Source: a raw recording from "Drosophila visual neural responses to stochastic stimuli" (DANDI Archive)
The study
The authors imaged neurons of the motion-detection circuit in the optic lobe of living fruit flies by two-photon microscopy during visual stimulation. They altered ion channel expression in single cell types to ask how the timing of excitatory and inhibitory inputs to T4 and T5 cells bears on the speed tuning of motion detection.

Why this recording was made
It is one of many, and this excerpt was not chosen for what it shows, so it may be uneventful. It comes from a female control fly with no manipulation listed. Mi1 neurons, excitatory medulla inputs to T4, express GCaMP6f, which brightens as calcium rises. There is one grey fluorescence panel, excited at 930 nm. The clip runs 0 to 59.69 s in 195 frames, about 0.31 s apart, each averaging 4 raw frames at a stated 13 Hz, so faster changes are blurred. Stimulus content and times are not stored, nor is the scale. Stored frames appear already motion-corrected, so black margins and jumps may occur; bleaching is uncorrected. Contrast is fixed, with light smoothing, and orientation may be rotated or mirrored. Horizontal stripes or uniform flicker are probably stray stimulus light. No structures are labelled.

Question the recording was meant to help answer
How does calcium in unmanipulated Mi1 neurons vary over time during visual stimulation?

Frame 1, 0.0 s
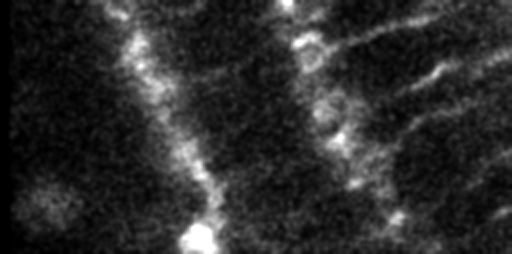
Mi1 neurons repeat once per column across the fly's medulla, each sending a neurite through its layers with arbors in M1, M5 and M9–10. From other work, L1 lamina cells release glutamate onto Mi1; when light increases this glutamate falls, Mi1 depolarizes, calcium enters, and its cholinergic M10 terminals (PMC5413067) excite T4 dendrites. L1 is not the whole story, because Mi1 still responds after losing its own glutamate-gated chloride channel, and GABA receptors also shape the response (PMC6845231). T4 compares this central excitation with input from neighbouring columns, including slower inhibition, to compute the direction of bright edges. How fast Mi1 rises and decays should therefore help set T4's speed tuning, and this control fly supplies the unmanipulated time course.

Here Mi1 processes from many columns align into two arbor layers, with thin, roughly parallel neurites running from one of them out of the field and only faint ones bridging the gap between layers. The clumpier layer, with its ring-like profiles, is probably M5. The more continuous band is then M9–10 or M1; I call it M9–10, but if the dim round body beyond it is a Mi1 soma, M1 would fit better, because Mi1 somata lie distal to the medulla. The very bright mass at one end of this band is unidentified. GCaMP6f is visible throughout, patchily, which could reflect resting calcium, expression level or how much neurite lies in the focal plane. One frame cannot separate rest from response.

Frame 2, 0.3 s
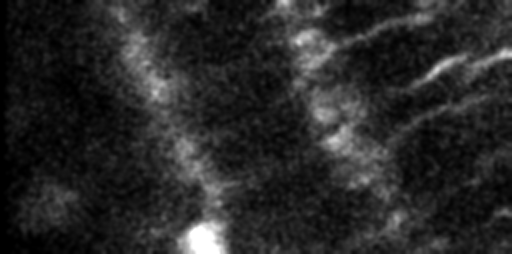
Mi1 calcium may have fallen in the putative M9–10 arbors, but brain movement is at least as good an explanation. GCaMP6f dims along most of that layer within 0.3 s, with its brightest patches losing the most. In other neurons GCaMP6f decays over a few tenths of a second, so a drop this fast could follow if L1 inhibition returned or an earlier light response ended, with less calcium then available to drive acetylcholine release onto T4.

However, the arbors also change shape: the ring-like profile in the other layer loses its clear outline, and bright spots there blur or fade. Meanwhile one of the neurites leaving that layer becomes brighter and longer in view, and the bright mass stays bright. One Mi1 neurite can differ from its neighbours, but changed outlines suggest that a slightly different depth of tissue was sampled. A calcium response would be more convincing if the same arbors rose and fell while keeping their shape.

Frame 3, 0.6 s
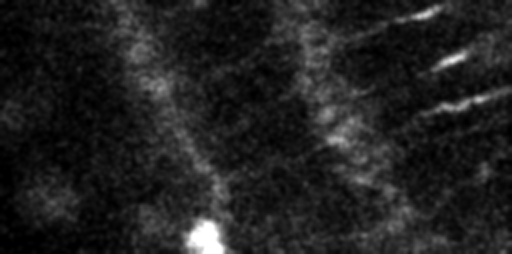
Mi1 calcium probably keeps falling, while the brain also shifts relative to the focal plane. GCaMP6f drops by roughly another third along both arbor layers in 0.3 s, continuing the first drop along the whole length of the tissue. A steady fall in every column fits calcium clearing after a response better than two unrelated shifts, as expected if inhibition of Mi1 has returned or its light response has ended.

Movement is real too. The neurites leaving the putative M5 layer are sampled along different stretches: one is now bright toward its outer end, its neighbour has shrunk to a short segment, and a third has gone from faint to bright. A short stub also appears beside the arbors. Neurites cannot remodel in 0.3 s, and a calcium signal should not cut them into new segments, whereas thin processes tilted through the plane would do this if the tissue moved in depth. In live flies, muscle contractions and haemolymph pulsation commonly move the brain this way. The M5 clumps lose or change their outlines for the same reason, so the size of the calcium fall is uncertain, although its direction is probably real.

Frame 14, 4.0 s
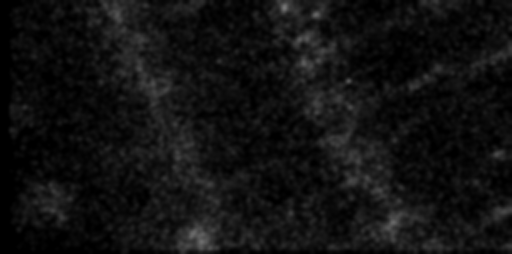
Mi1 neurites and arbors have probably lost calcium from a high starting level, and movement alone does not explain the dimming. Both arbor layers, the neurites leaving the putative M5 layer and the bright mass lose most of their GCaMP6f signal by 1.2–1.5 s, then stay low. Movement continues, with neurite segments vanishing and returning, but at 3.4 s the tissue comes back close to its 0.6 s view: the same three neurites reappear, far dimmer.

The round, soma-like body roughly halves while the arbors lose about three quarters of their starting signal, which argues against a uniform loss of excitation light or simple bleaching, though neither is excluded. Fly somata often show weak calcium signals, so a fall concentrated in neurites would fit. The excerpt opens about 55 s into a longer recording, so laser onset is not the cause; most likely it catches the end of a response to earlier light, when returning inhibition from L1 or adaptation cuts calcium entry. No later rise stands out from the movement.

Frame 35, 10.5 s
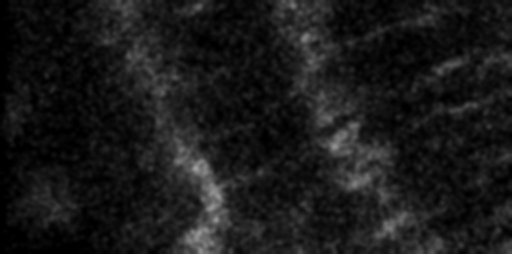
Mi1 calcium has probably risen again in a group of neighbouring columns, the first convincing increase since the initial fall. GCaMP6f stays low through 9.2 s, then by 10.5 s brightens strongly along the stretch of putative M9–10 nearest the bright mass and more modestly in the M5 clumps and some outgoing neurites. The soma-like body stays dim, so a global increase in excitation light is unlikely.

Movement still contributes, since different neurite segments come into view. However, at 7.4 s a similar set of neurites was visible while these M9–10 arbors were dim, which favours calcium over a change of depth alone.

Columns map neighbouring points in visual space, so a patchy rise could mean that light increased over part of the view, releasing those Mi1 cells from L1's glutamatergic inhibition. Their M10 terminals would then excite nearby T4 dendrites more. Without stimulus times, this link remains a guess.

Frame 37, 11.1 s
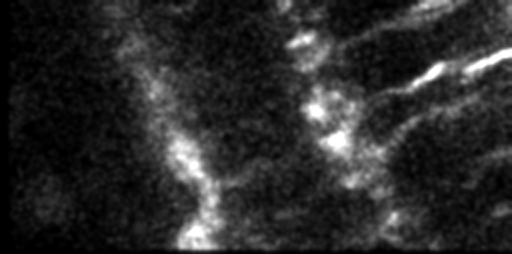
Mi1 calcium climbs steeply in a few neighbouring columns, so the rise at 10.5 s was only its onset. By 10.8 s a stretch of putative M9–10 and one M5 clump brighten strongly. By 11.1 s a second M5 clump and an outgoing neurite follow, the neurite becoming one of the brightest structures in view. The soma-like body stays dim, again arguing against extra excitation light.

Outlines sharpen as the rise begins, so a depth shift probably contributes. From 10.8 to 11.1 s, however, the ring-like M5 profiles and neurites largely keep their shape while several brighten, the better evidence for calcium I wanted earlier.

The active M9–10 stretch, M5 clumps and neurite roughly line up along the column axis, as expected if depolarization spreads through whole Mi1 cells. Light increasing over part of the view, lifting L1's inhibition, could explain this. The later clump might reflect a stimulus reaching another column, but movement or noise could also stagger it.

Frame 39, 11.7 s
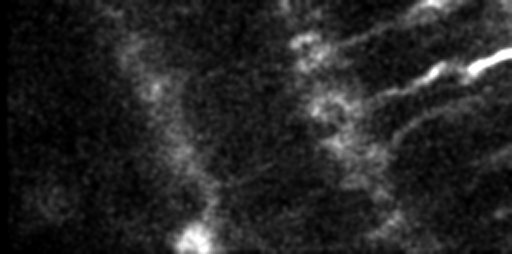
Calcium is falling in the Mi1 arbors that rose first, while their neighbours peak slightly later, so the transient passes along the layers before it ends. GCaMP6f in the active M9–10 stretch near the bright mass is clearly lower by 11.4 s and close to its neighbours by 11.7 s. At 11.4 s, however, the M9–10 stretch farther from the mass and the M5 arbors farther along that layer are still gaining signal, and they fade only by 11.7 s. Each place stays above half its peak for only about 1 s. The band and the ring-like M5 profiles stay recognisable, so calcium explains this better than movement.

The steep fall suggests that calcium entry dropped sharply, while pumps and buffers cleared what remained. In other flies Mi1's response to a light step peaks and decays to a plateau within 2 s (PMC6845231), so returning L1 inhibition or adaptation could be responsible. T4 would then lose this excitation quickly, though GCaMP6f probably lags the voltage. The staggered peaks could mean that the light increase reached neighbouring points of the view one after another.

The brightest outgoing neurite has not visibly fallen, but it saturates the display. Its M5 arbor also peaked late and is still raised, so its column may simply be later. The bright mass peaks late too.

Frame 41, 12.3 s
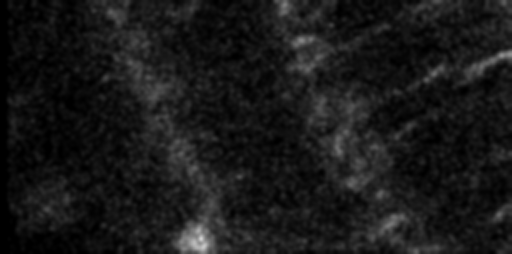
Mi1 calcium is now falling in the outgoing neurites as well, so the decline that began in the arbors has spread to nearly everything in view. The brightest neurite loses most of its GCaMP6f signal, with a steep drop by 12.0 s and a smaller one by 12.3 s. It keeps its course while fading, which favours calcium loss, though its neighbour breaks into a short segment and some M5 outlines change, so depth shifts still contribute.

This neurite fades after the M9–10 arbors near the bright mass, but at much the same time as the M5 arbor it joins. The delay therefore looks like the timing of its own column, stretched by display saturation at the peak, and gives little reason to think that the neurite clears calcium more slowly than its arbor.

Both arbor layers also dim further, consistent with a shared loss of excitatory drive, such as returning L1 inhibition. The bright mass declines too, so it probably shares that drive. The soma-like body does not dim, arguing against lost excitation light.

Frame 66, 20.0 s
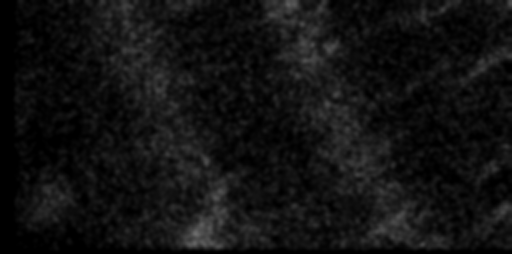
Mi1 calcium settles back to a low level and stays there, with no second response. GCaMP6f in both arbor layers and the outgoing neurites falls further until about 13.8 s, then varies only slightly. At 18.8 s a ring-like M5 profile and its attached neurite return in much the same view as at 12.3 s, but dimmer, so calcium loss explains the decline better than depth alone. The bright mass fades over the same period, so it follows these columns, while the soma-like body changes little.

For about 6 s no arbor rises even briefly in the way it did at 11 s, so these columns were quiet and not merely caught between responses. Low calcium would fit L1 again releasing enough glutamate to hold Mi1 down, or a lack of light increases in these columns, leaving T4 with little Mi1 excitation. Both are guesses.

The smeared M5 outlines and altered neurite segments at 20.0 s probably reflect brain movement, not a new calcium change.

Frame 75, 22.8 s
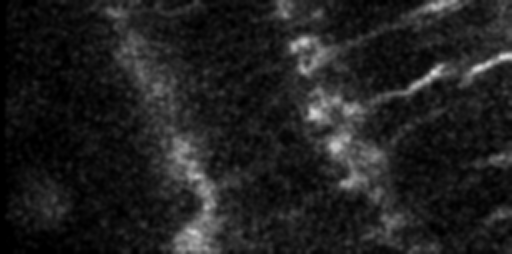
Mi1 calcium rises a second time, in several columns and both layers. GCaMP6f increases modestly by 22.2 s, at first as much in M9–10 and M5 farther from the bright mass as near it, then by 22.8 s climbs steeply in several M5 clumps, the outgoing neurites and the putative M9–10 stretch near the mass. The soma-like body stays dim, so extra excitation light is unlikely. The earlier transient began at the near end, so the order of columns is not fixed, which fits timing set by what each column sees better than built-in delays.

The M5 outlines sharpen abruptly, so the tissue has probably also moved in depth, exaggerating the rise. Yet the brightest neurite could be followed along much the same course at 20.3 s, when it was dim, which favours calcium.

This neurite brightens along with the M5 arbor it joins, as expected if depolarization spreads through the whole cell. Light increasing over part of the view could lift L1's inhibition from these cells. High signal near 0, 11 and now 23 s hints at a repeating stimulus, but three episodes cannot establish that.

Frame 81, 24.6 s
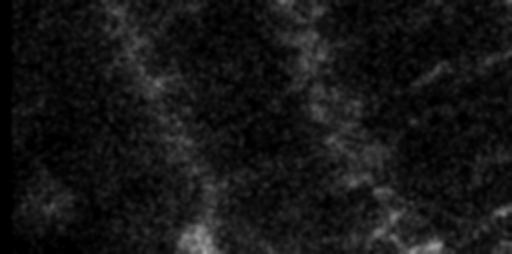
Mi1 calcium peaks and then clears, completing a second transient with a more gradual start than the first. GCaMP6f is highest at 23.1–23.4 s, when one M5 arbor and the outgoing neurite that joins it are among the brightest structures, probably because they belong to one strongly driven cell; an adjacent M5 clump rises nearly as much. Both arbor layers then fade from 23.7 s and are near their low level by 24.3–24.6 s. The neurite falls in step with its M5 arbor, both losing half their rise by about 23.8 s; it stays conspicuous at 24.0 s only because it started so bright. It keeps its course while fading, and the soma-like body barely changes, so calcium loss explains this better than movement or lost excitation light. Calcium seems to leave the arbor and neurite of a cell together.

Renewed L1 inhibition or adaptation could have cut calcium entry, leaving pumps to clear the rest and T4 with less excitation.

The bright mass rises with the arbors but outlasts the M9–10 stretch by about 0.5 s, so it shares their drive yet clears slowly or is driven longer. At 24.6 s, M5 arbors farther along the layer look brighter as others dim; a later-responding column or a depth shift could explain that.

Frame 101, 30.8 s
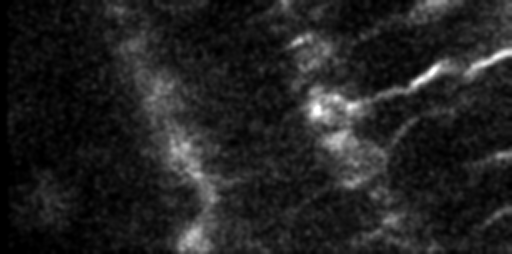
Mi1 calcium falls to a low level, stays there for several seconds, then rises a third time. The M5 arbors that stayed bright at 24.6 s fade over the next second or two, and no clear response follows until a slight rise in one outgoing neurite at 29.8 s. By 30.8 s, GCaMP6f climbs steeply in that neurite and the ring-like M5 arbor it joins, probably the same strongly driven cell as in the second transient. Neighbouring M5 arbors and much of putative M9–10 rise less.

The neurite keeps its course while brightening and the soma-like body stays dim, favouring calcium entry, although sharper outlines and newly visible neurites suggest some depth shift too. The bright mass changes less than these arbors, so its drive is only partly shared.

Light increasing over these columns could again relieve L1's inhibition and strengthen T4 excitation. The roughly 8 s gap since the second response, versus about 12 s before it, weakens my hint of a regularly repeating stimulus.

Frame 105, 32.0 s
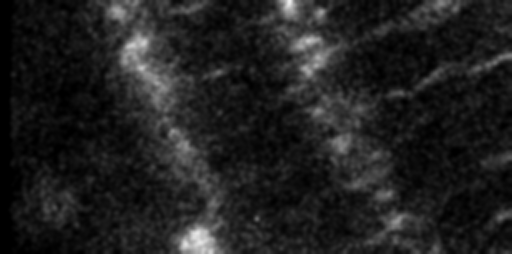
Mi1 activity passes from one group of columns to another, so the third transient ends in some cells while neighbours are still rising. In the strongly driven cell, the ring-like M5 arbor and its neurite both start to dim after about 31.1 s and fade together by 32.0 s, so neither outlasts the other. Meanwhile the adjacent M5 arbor, and the M9–10 stretch farther from the bright mass, brighten to about 31.7 s. M9–10 nearer the mass had risen about 1 s before that far stretch; it holds its level until about 31.4 s and has clearly faded by 32.0 s.

Because both layers shift the same way, columns responding in sequence explain this better than a depth change alone, though altered outlines and newly visible bridging neurites at 32.0 s show that depth also changed. The near columns also led at 11 s, by a few tenths of a second. A bright edge or patch moving across the view could lift L1's inhibition column by column, giving T4 the staggered excitation it compares, but that is a guess.

The bright mass also rises by 31.7 s, so its weak change at 30.8 s may have been a delay, and a single travelling edge does not easily explain it.

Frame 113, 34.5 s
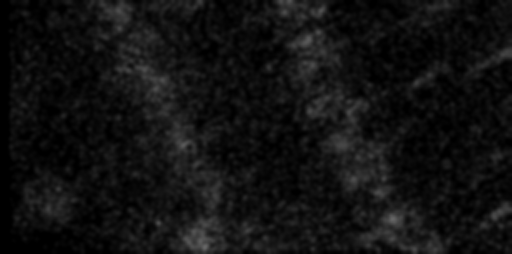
Mi1 calcium drops in the columns that responded last, ending the third transient throughout the field. GCaMP6f falls steeply in the late-active M9–10 stretch and its M5 neighbours by 32.3 s, nears its low level by 32.9 s, and then varies little. The later columns therefore had a brief response of their own, which supports the idea of staggered activity, although a depth shift probably sharpened the first step, since arbor outlines blur and the bridging neurites disappear. The soma-like body barely changes, arguing against lost excitation light.

With calcium entry reduced, perhaps by returning L1 inhibition or adaptation, pumps would clear the remainder and acetylcholine release onto T4 should fall. The bright mass is still prominent at 32.3 s and fades more gradually through 34.5 s. As in the second transient, it outlasts the M9–10 arbors, so slow clearance remains likely, though longer drive is possible. Later flickering of neurite segments fits brain movement, not a fourth response.

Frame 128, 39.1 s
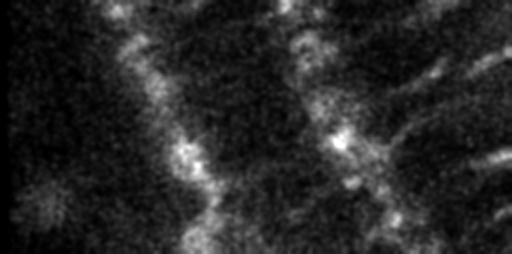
Mi1 calcium rises a fourth time, now along both arbor layers and most steeply in a few neighbouring columns. GCaMP6f stays low until about 38.2 s, when it is at most slightly raised. By 39.1 s the putative M9–10 stretch near the bright mass and an M5 arbor roughly in line with it are brightest, at more than four times their low level, as if whole Mi1 cells there were depolarized together. Outgoing neurites brighten too.

This time the soma-like body brightens as well, nearly doubling, and it does so by 38.5 s, before most of the arbor rise. Arbor outlines sharpen and a thin neurite becomes traceable from M5, so the tissue has probably shifted in depth. That cannot easily explain a rise so much larger in these columns than in the soma-like body or the rest of M9–10, so calcium entry is still the better reading for them, but the weaker rise elsewhere is less certain. Light increasing across part of the view, most in these columns, could lift L1's inhibition and strengthen the drive onto T4.

The second, third and fourth rises start roughly 8 s apart, which partly revives the idea of a repeating stimulus, though the 12 s gap before them does not fit.

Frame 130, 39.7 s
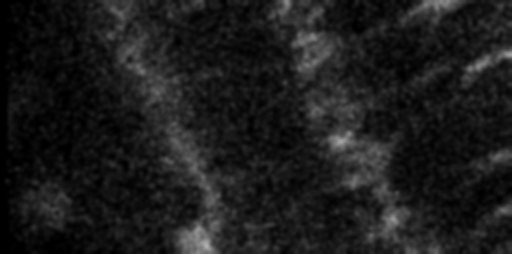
Mi1 calcium drops almost as soon as it has peaked, so the fourth transient is brief. In the putative M9–10 arbors nearest the bright mass, GCaMP6f loses more than half of its rise by 39.4 s and little of the peak is left by 39.7 s. The brightest M5 arbor fades over the same two steps but stays slightly above its neighbours, as expected if whole cells in these columns lost their drive together. Returning L1 inhibition or adaptation could have cut calcium entry, leaving clearance to finish the job and T4 with less excitation.

The outgoing neurites do not behave alike. One is still bright at 39.7 s along much the same course, but it peaked later and falls with the M5 arbor it joins; another, which peaked at 39.1 s, dims along with the strongly driven arbors. Column timing therefore explains the difference without slower clearance in the neurites.

The thin neurite from M5 disappears, the M9–10 outline softens and the soma-like body loses about a quarter of its signal, so movement probably exaggerates the fall. The arbors lose far more than the soma-like body, however, and the bright mass again outlasts M9–10.

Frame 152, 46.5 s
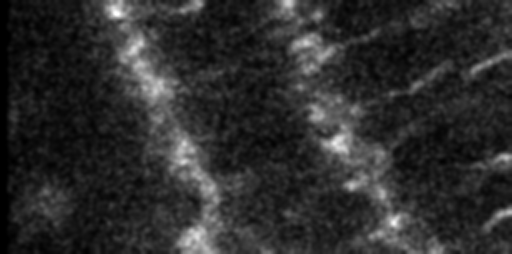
Mi1 calcium jumps in both arbor layers at 41.5–41.8 s, about 2.5 s after the fourth transient, and then stays raised instead of falling back within about a second. After a trough at 40.9–41.2 s, GCaMP6f climbs along the length of both layers and in the outgoing neurites. It falls partway by 43.1 s, stays patchily at about two to three times its low level, and peaks again in far M9–10 near 46.5 s.

The dark background more than doubles in the same two frames and horizontal stripes appear, as expected of stray light from a brighter or more strongly flickering display. That light adds roughly equally everywhere and accounts for only a small part of the arbor rise. The soma-like body brightens too, to about 1.6–1.9 times its low level after the background is subtracted, and the arbors are sharper, so depth or excitation could add some. The rise in the arbors is larger, so Mi1 calcium probably did increase.

One guess is that the stimulus changed here, and that a brighter or continually fluctuating display kept driving Mi1 before its calcium cleared. In other flies Mi1 holds a plateau during steady light, supported mainly by GABA receptors and not by the fast glutamate channel (PMC6845231). T4 would then receive prolonged excitation.

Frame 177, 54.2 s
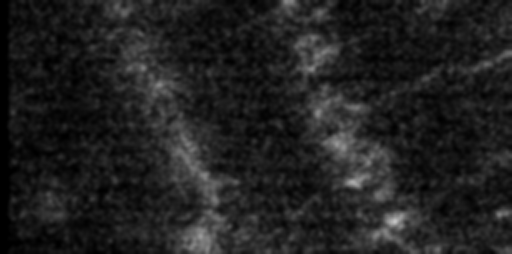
Mi1 calcium stays raised, easing unevenly after about 51 s without returning to its earlier low level. GCaMP6f dips at 47.7 s, but blurred arbors and a brighter soma-like body point to movement there. By 48.9 s both arbor layers and an outgoing neurite are bright again. One M5 arbor is still bright at 50.5 s while much of M9–10 is fading, and at 51.7 s the M5 arbors keep much of their 46.5 s layout but are dimmer, so the raised level was not merely better focus.

The two ends of M9–10 then part company. The stretch farther from the bright mass fades most, approaching its early low level by 54.2 s, whereas the nearer stretch and the M5 arbor in line with it flare again at 53.5 s before dropping by 54.2 s. Even then most arbors remain at about twice their early low level once the raised background is allowed for. Fewer light increases in some columns, or adaptation, could have reduced their calcium entry and drive onto T4 while others stayed active.

A single M5 spot farther along the layer flares at 52.6–52.9 s, perhaps one column responding, though it could have moved into focus. The background stays bright and striped throughout, so the display had probably not gone back to its earlier state.

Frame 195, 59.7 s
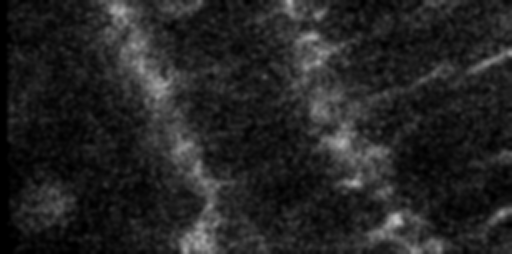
Mi1 calcium rises again within a second, and activity then seems to pass between columns. At 55.1 s, GCaMP6f is brightest in putative M9–10 nearest the bright mass and in the middle M5 arbors, while the soma-like body stays dim, so extra excitation light is an unlikely cause. By 56.9 s the M9–10 stretch farther from the mass has become the brighter one, the nearer stretch has faded somewhat, and an outgoing neurite peaks. The third transient shifted the same way, so a moving light edge relieving L1's inhibition in sequence remains a reasonable guess, giving T4 staggered excitation.

At 57.2 s the stray background light falls for one frame almost to its level before 41.5 s. The arbors dip in that frame but stay at about twice their early low level, so the raised signal is not just stray light. They recover by 58.2 s, most strongly in the middle M5 arbors.

Bridging neurites appear at 57.8 s, then outlines soften and the soma-like body becomes clearer by 59.7 s, so depth shifts confuse the later decline. Signal at the end remains above the 54.2 s level, especially in far M9–10, and the clip ends before a return to low calcium. Overall, these Mi1 cells show brief, partly column-specific transients followed by sustained, fluctuating activity, but their link to the stimulus is untested.

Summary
Mi1 neurons carry light-increase signals to T4. In other work, a light increase reduces L1's glutamatergic inhibition, so Mi1 depolarizes, calcium enters and its M10 terminals excite T4 dendrites; GABA receptors also contribute, mainly to the sustained part (PMC6845231). Here GCaMP6f follows calcium in two arbor layers, probably M9–10 and M5, and in the neurites leaving M5.

Calcium starts high, probably late in a response, and falls by about 1.2–1.5 s. Four transients then peak at about 11.1–11.4, 23.1–23.4, 30.8–31.7 and 39.1 s. Most arbors stay above half their peak for about 0.7–1.9 s and return to a low level. At 41.5 s the pattern changes: the arbors jump and stay raised, at roughly two to four times their earlier low level, with fluctuations. They ease around 51.7–54.2 s, mostly in far M9–10, but most remain about double, and they rise again before the clip ends.

Columns do not always respond together: one neurite dominates at 11.1, 23.1 and 30.8 s, another at 39.1 s. Reduced L1 inhibition could drive the rises, and its return or adaptation the falls, but neither is observed. Brain movement alters many apparent amplitudes.

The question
The movie answers this partly. Unmanipulated Mi1 calcium shows separate transients of about 1–2 s on a quiet baseline for 41 s, then sustained, fluctuating activity, and it differs between neighbouring columns. The rise at 10.8–11.1 s and fall by 11.7–12.3 s are good evidence, because arbors change while largely keeping their shape and the soma-like body stays dim. The frames at 22.8–24.3 s and 30.8–32.3 s add a slower-starting and a staggered response. The fourth rise is less clean, since the soma-like body nearly doubles too.

The movie cannot show which light changes caused these events, their latency or Mi1's true kinetics. Stimulus times are missing, averaging blurs fast changes, and depth shifts and bleaching confound amplitudes. From 41.5 s the background also more than doubles and becomes striped, probably stray display light, so amplitudes before and after are not directly comparable.

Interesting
First, the jump in the arbors at 41.5 s coincides with the background step, as if a new stimulus had begun and moved Mi1 from brief transients to sustained activity. Stray light alone does not explain it: when the background drops for one frame at 57.2 s, the arbors remain at about twice their early level. Confidence is moderate, because the soma-like body brightens as well. The stimulus log and a calcium-insensitive marker would settle it.

Second, activity passes between neighbouring columns. Near M9–10 leads far M9–10 by about 0.35 s in the first transient and 1 s in the third, with M5 shifting the same way, and again from 55.1 to 56.9 s. In the second transient the far columns rise first. A changing order favours the stimulus over fixed column delays. Confidence is moderate for the first and third, low for the others. Mapping each column's receptive field and reversing the motion should reverse the order if an edge causes it.

Third, an outgoing neurite looks as if it outlasts the arbors at 11.7, 24.0 and 39.7 s, but in each case its fall closely matches the M5 arbor it joins, with display saturation adding to the first. Arbor and neurite of a cell therefore seem to clear calcium together, within the 0.3 s resolution. Confidence is moderate; fast volumetric imaging of single labelled Mi1 cells would test it.

